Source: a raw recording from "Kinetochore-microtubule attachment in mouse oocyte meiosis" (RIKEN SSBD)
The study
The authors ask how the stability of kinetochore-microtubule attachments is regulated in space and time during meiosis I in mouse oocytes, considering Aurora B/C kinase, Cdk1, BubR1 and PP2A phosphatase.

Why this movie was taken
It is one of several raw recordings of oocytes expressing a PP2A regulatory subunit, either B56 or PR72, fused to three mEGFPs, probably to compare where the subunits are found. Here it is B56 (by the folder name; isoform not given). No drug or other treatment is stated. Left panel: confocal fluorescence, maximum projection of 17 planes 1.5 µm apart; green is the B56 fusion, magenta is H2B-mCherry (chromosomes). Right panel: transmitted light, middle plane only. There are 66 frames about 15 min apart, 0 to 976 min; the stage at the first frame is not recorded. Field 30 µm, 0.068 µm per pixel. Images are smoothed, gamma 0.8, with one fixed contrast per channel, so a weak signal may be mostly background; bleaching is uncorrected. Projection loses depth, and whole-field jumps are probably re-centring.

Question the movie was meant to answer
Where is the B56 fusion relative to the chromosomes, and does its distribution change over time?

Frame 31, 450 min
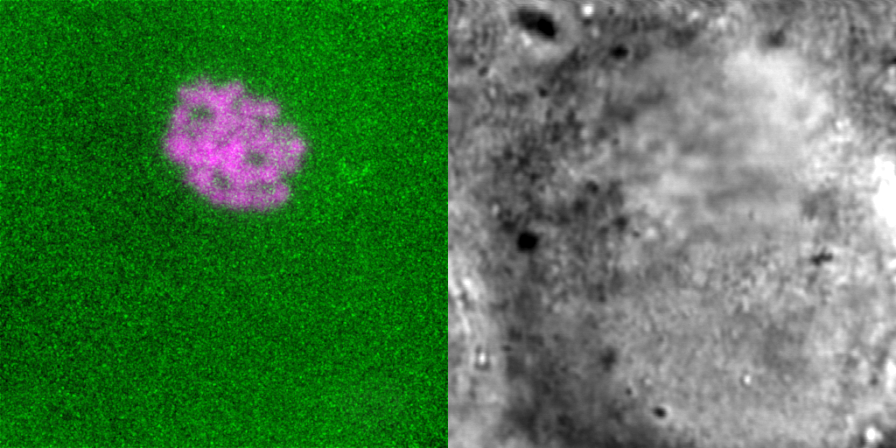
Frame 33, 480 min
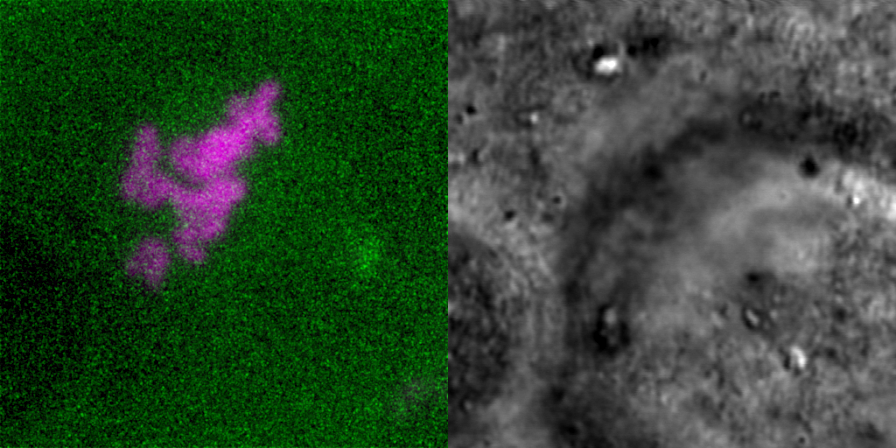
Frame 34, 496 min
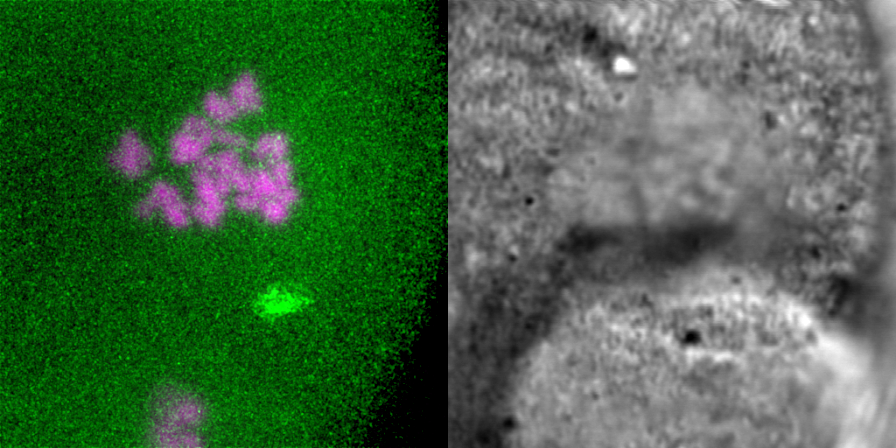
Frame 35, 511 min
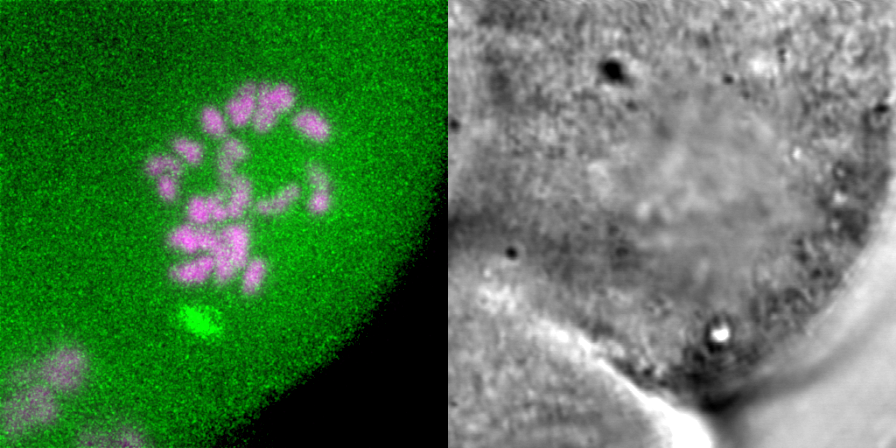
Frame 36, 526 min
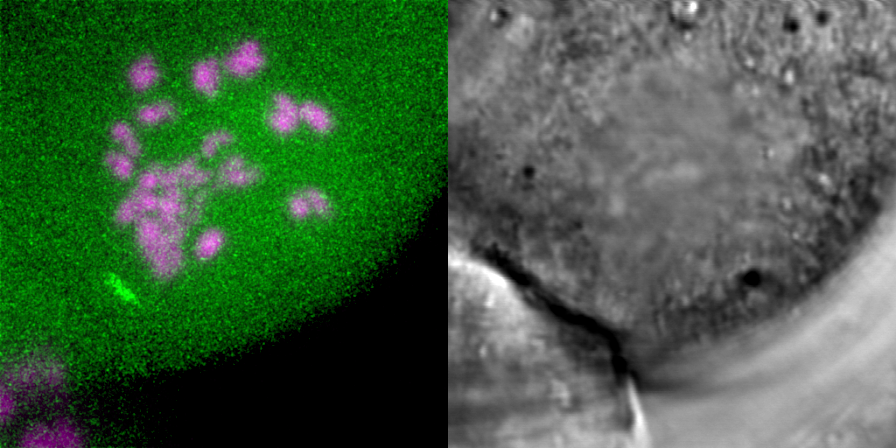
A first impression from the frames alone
B56 concentrates late and abruptly at the probable midbody. Seen: anaphase has begun by 405 min, but B56 forms only a faint, irregular patch at 450 min, is hard to find at 465 and is a small compact patch at 480. Between 480 and 496 min it becomes an intense body, then narrows to a thin rod or plate by 526. The surrounding cytoplasm does not brighten in proportion, and the chromosomes never show a comparable signal. Inference: B56 may be recruited at a specific late step, such as ring closure or midbody compaction, rather than loading gradually on the midzone from anaphase onset. PP2A-B56 could oppose Aurora B/C there or influence abscission timing. Established knowledge: Aurora B kinase is a midbody regulator in somatic cells. The background concerns kinetochores, so this site is not explained by it.

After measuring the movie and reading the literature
B56 phosphatase marks the oocyte's dividing bridge
In three of four mouse egg cells filmed, a tagged phosphatase subunit collected into a bright body near where the first polar body pinches off, but without a control tag we cannot say it is specific, and its seemingly sudden arrival cannot be separated from how the microscope sampled the cell.

First, what could not be tested. Only maximum projections were available, so full-depth sums, the decisive test of abruptness, could not be run. There is no tag-alone movie, no tubulin or ring marker, and neither PR72 movie opened showed a usable division. Specificity, mechanism and function are therefore untested.

What is seen: when the oocyte divides, a green-only body forms near the egg-polar body boundary in 3 of 4 B56 oocytes. In L20 it reaches local z 28.9 at 496 min, against at most 6.8 in frames 10-27, and narrows from about 3.2 x 1.7 to 2.5 x 0.9 um by 526 min. L13 and L21 have bodies from 450 min. Their ratios to cytoplasm, around 20, rest on near-black cytoplasm and are not calibrated. L4 shows none, though its bridge may be outside the imaged depth.

'Late' is not established. L20 at 420 min, a frame the first reader was not shown, has a streak between the egg set and chromosomes at the field edge, z 9.2. L13 at 405 min has a plate about 12 um wide. So 2 of 4 oocytes have earlier midzone-like signal. Against this, L20 at 405 and 435 min is within noise, L21 has nothing before 450 min, L4 frame 32 shows nothing, L13's plate is absent one frame later, and L13 carries other green bodies before anaphase. A real delay remains possible.

'Abrupt' is not established either. The excess triples between 480 and 496 min, but the body later falls and recovers by similar factors between neighbouring frames up to 646 min. Cytoplasmic brightness changes across the jump, and 496-526 min contain clipped pixels. A 25 um stack following chromosomes through a tilted spindle, shown as a projection, could have produced the step. It is less able to produce the body itself, which recurs in three oocytes at one site and stage.

The best reading is B56 enrichment in the midbody region, perhaps after an earlier midzone pool. Passive trapping or aggregation of the overexpressed fusion is the main rival.

The nearest paper opened, PMC7787666, places B56 on the anaphase I central spindle of worm oocytes. Mitotic PP2A-B56 with KIF4A opposes Aurora B there, as cited in PMC7108865. Mouse-oocyte MKLP1 takes the same midzone-to-midbody route (PMC10602078). What is left as new is B56 at the mouse oocyte bridge, not found in the searches made. The source abstract does not mention it; its Figure S3 was not accessible. This is a new case of a known kind, of moderate interest at most.

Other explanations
1. True late, abrupt recruitment at ring closure or midbody compaction: about 25%. For: L20 405 and 435 min within noise, L21 nothing until 450 min, then bright. Against: L20 streak at 420 min, L13 plate at 405 min, equally large swings in L20 after 541 min.
2. Passive trapping, or aggregation of an overexpressed 3xmEGFP fusion, in the dense bridge: about 25%. For: no 3xmEGFP-alone movie; L13 green crescent before anaphase; persistence as a remnant. Against: recurring position in three oocytes and narrowing in L20.
3. Autofluorescent or extracellular debris: about 5%. For: the L20 body lies outside the egg outline at 586-646 min. Against: same site and stage in three oocytes.
4. General to PP2A subunits rather than B56: open; no PR72 division was imaged usably.
Percentages for rivals overlap with the main reading, since passive trapping could also produce midbody enrichment.

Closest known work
Nearest opened: PMC7787666 (passages read): in C. elegans oocytes both B56 subunits and the PP2A scaffold are on the anaphase I central spindle. Same: B56 between segregating homologues in female meiosis I. Differs: worm, BUB-1 dependent, scaffold signal gone by late anaphase, no midbody body in the passages read. Left as new: a B56 body at the polar body bridge of mouse oocytes.
PMC10602078 (opened): mouse oocyte MKLP1-GFP goes from midzone at anaphase I onset to midbody cap and remnant. Same place and order; no PP2A hit in the passages read.
PMC7108865, PMC12357305, PMC6778137, all opened in part: KIF4A and PP2A-B56 at the mitotic anaphase central spindle, PP2A implicated in cytokinesis. Their source, Bastos 2014 JCB, was not found or opened.
PMC6398977 (opened) and PMC7072534 (opened): no midbody B56 in the returned passages.
PMC5268449 (abstract only): Kif4 in mouse oocyte meiosis, a possible recruiter.

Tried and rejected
Tests that could not be run: full-depth sums (only maximum projections supplied), 3xmEGFP alone, tubulin or ring marker, finer time steps, PR72 through division (the five-movie limit was spent; L14 and L9 unopened).
Projection as a timing curve: rejected (swings, clipping, depth change). Ratios to background after 586 min: meaningless, background is black outside the cell. PR72 L10 as a negative: rejected; frame 36 even has a diffuse patch, smoothed peak 2.9 times cytoplasm against 2.3-2.7 nearby, with almost no chromosomes in view. L4: counted as not seen, not as a proven absence; frames 36 and 41 are black and the bridge may be out of depth. Brightness between movies: not compared, contrast is per movie.

